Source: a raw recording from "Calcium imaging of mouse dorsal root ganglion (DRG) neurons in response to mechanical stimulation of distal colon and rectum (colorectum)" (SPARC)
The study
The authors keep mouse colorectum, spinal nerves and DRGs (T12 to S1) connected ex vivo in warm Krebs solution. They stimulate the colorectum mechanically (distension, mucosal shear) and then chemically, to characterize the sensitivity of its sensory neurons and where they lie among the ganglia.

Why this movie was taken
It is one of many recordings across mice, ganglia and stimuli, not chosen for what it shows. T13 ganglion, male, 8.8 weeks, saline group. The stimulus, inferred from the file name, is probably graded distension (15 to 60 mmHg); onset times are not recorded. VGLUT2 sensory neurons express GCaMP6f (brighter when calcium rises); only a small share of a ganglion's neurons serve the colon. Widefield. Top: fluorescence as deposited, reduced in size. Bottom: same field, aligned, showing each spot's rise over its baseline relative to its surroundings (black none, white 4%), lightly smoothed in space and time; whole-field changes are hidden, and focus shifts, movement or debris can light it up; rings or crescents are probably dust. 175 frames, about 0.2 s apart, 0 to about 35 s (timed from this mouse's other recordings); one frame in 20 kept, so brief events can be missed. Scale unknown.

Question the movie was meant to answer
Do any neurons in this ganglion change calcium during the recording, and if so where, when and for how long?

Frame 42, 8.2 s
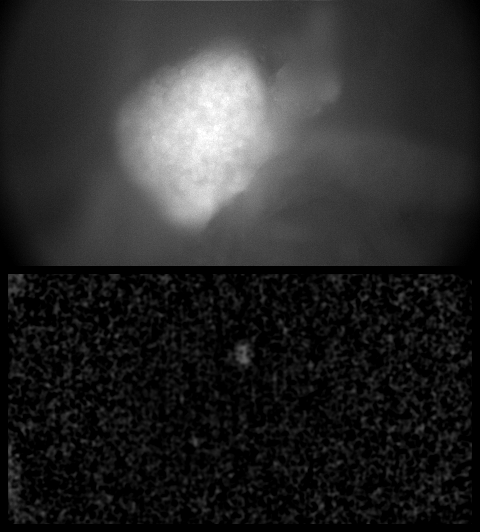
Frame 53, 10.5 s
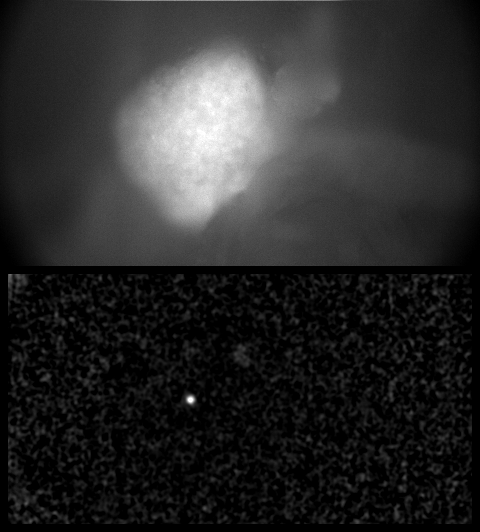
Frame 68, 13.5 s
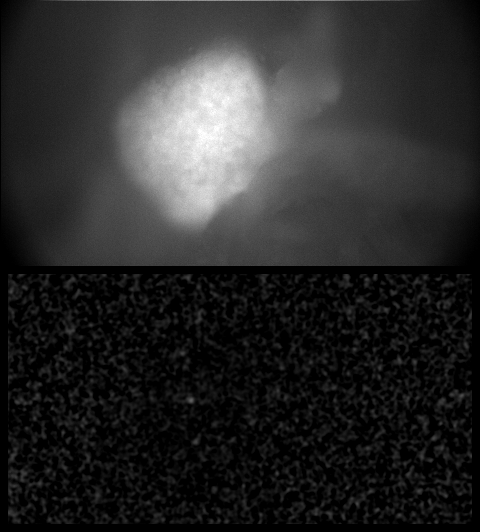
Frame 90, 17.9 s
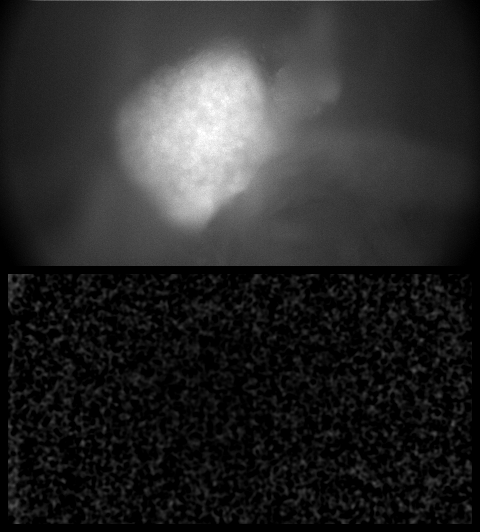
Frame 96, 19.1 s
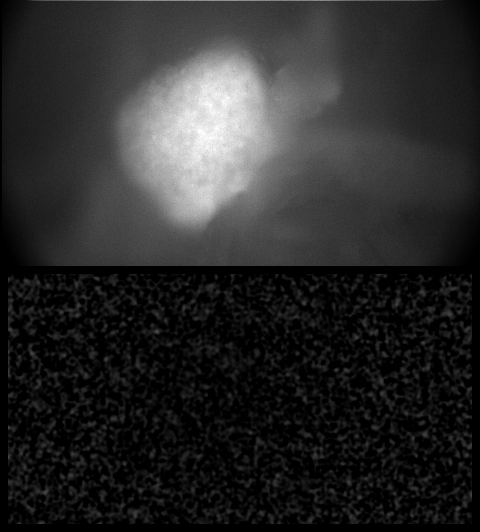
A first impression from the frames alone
One soma loads calcium in two pairs of abrupt steps, and the second pair is larger. The notes record jumps at about 9.9 and 10.3 s (near 3%, then 5.5%) and at 11.7 and 12.3 s (near 5%, then 7%), with a return close to baseline between pairs. The compact spot is bright at 10.5, 11.9 and 12.9 s, and quiet somata surround it. The first jump of the second pair, from near baseline, is larger than the first jump of the first pair, so residual calcium summation does not simply explain the growth. I infer that the cell fired more spikes per cluster, or that more spikes invaded the soma, as drive increased. Two pairs are too few to establish a rule.

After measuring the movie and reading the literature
One nerve cell's second calcium burst was larger
One sensory neuron in a mouse ganglion brightened in two short bursts of two sudden steps, the second burst larger, which a few extra nerve impulses falling between sampled frames could explain but which one example cannot prove.

What could not be tested comes first: no spikes were recorded, stimulus onset is unknown, and only one frame in twenty is available. The claim therefore covers one soma, two bursts and four steps.

The observation is real. In the deposited fluorescence, not the smoothed panel, the soma rose by 3.25 and 3.22% at frames 50 and 52, fell to 0.73% at frame 58, then rose by 5.65 and 3.94% at frames 59 and 62. Frame noise is about 0.36%, and the largest jump at 562 sampled control positions was 2.5%. Alignment does not create the steps. The tissue moved a fraction of a pixel between the bursts' starts, but that could account for only about 0.3%.

Excerpting matters more. Because frames are 0.2 s apart, two close spikes appear as one tall step, and a spike is caught at an arbitrary point of its rise or decay. It could not have produced the bursts, but it can produce unequal steps. Simulated trains with equal spike numbers in both bursts gave a first-step difference this large in 13-16% of trials. One example of growth is thus weak evidence for a trend.

The likeliest reading is a burst of about three spikes followed by a burst of four or more. Four equal events do not fit. Seven equal spikes fit best among the equal-spike models, split three and four. Against this, events of unrestricted size fit mildly better (5.5-9.6 BIC), ten equal spikes had a lower chi-square than seven, and the fitted unit of 2.75-3.1% is under the published 3.5% for a single spike. So the spike counts are inferred and soft.

In the one other recording at this focal plane, during mucosal shear, the same neuron fired a longer train with decay-corrected increments of 2.6-6.9%. The tall step is ordinary for this cell. The growing pair pattern did not recur there, nor in a second soma that stepped in three of three recordings in which it was active. The layer-1 recordings and the noisy T12 recording could not test it.

The first reader is right that linear summation of visible fluorescence does not explain the tall step, which starts near baseline. Indicator nonlinearity, graded calcium and fuller soma invasion remain open. Rising drive is untested.

The nearest paper opened, PMC6513768, paired voltage with GCaMP6f in colorectal-level ganglia and already reported that faster firing blurs single spikes and raises fluorescence. What remains new is only this trace. The unreduced stack could show whether the tall step is a doublet.

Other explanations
1. Graded calcium per event, including fuller soma invasion (about 20%): four free sizes (3.7, 4.1, 5.7, 5.9%) fit best by BIC. No measurement distinguishes a larger event from two close spikes.
2. Equal spike numbers with chance timing and sampling (about 10%): yields the first-step difference in 13-16% of simulations; the two-and-two equal version fails on the whole trace, three-and-three was not fitted separately.
3. Indicator supralinearity or residual calcium unseen at low fluorescence (about 8%): not excluded. In lyr2_2 increments do not grow with residual fluorescence (rho -0.24, p 0.42, n=14); in the main movie rho is +0.40 but n=4. Within pair 1 the raw second step was not larger, though decay-corrected it was (4.1 against 3.2).
4. Focus, movement, debris or processing (about 2%): see checks.

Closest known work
Nearest: PMC6513768 (opened passages): concurrent intracellular voltage and GCaMP6f in L6 DRG; spikes resolved to 4 Hz, not reliably at 8 Hz, where raised fluorescence qualitatively estimates rate. Left as new: only this one T13 trace with two unequal bursts.
PMC7991386 (opened): same preparation and indicator, similar step size; no discussion of this pattern found in the part read.
PMC6709205 (opened passages): peak amplitude rises with longer trains; GCaMP6s, parvalbumin DRG neurons.
PMC4686302 (opened passages): model of spike propagation at the DRG T-junction; no imaging.
PMC8060029 (search result only): spike-to-fluorescence relation in cortical GCaMP6 mice.
PMC9847955 (search result only): spike filtering in DRG.

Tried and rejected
Motion, focus, saturation, duplicate frames, display smoothing and disc size as causes. Four equal events with free timing. Residual fluorescence as predictor in lyr2_2. First-step growth as proof of more spikes: weakened by simulation. Layer-1 recordings as negative controls for the main cell. T12 distension movie as comparison: traces too noisy. Tissue shift as stimulus marker: follows the first step and recurs without events.

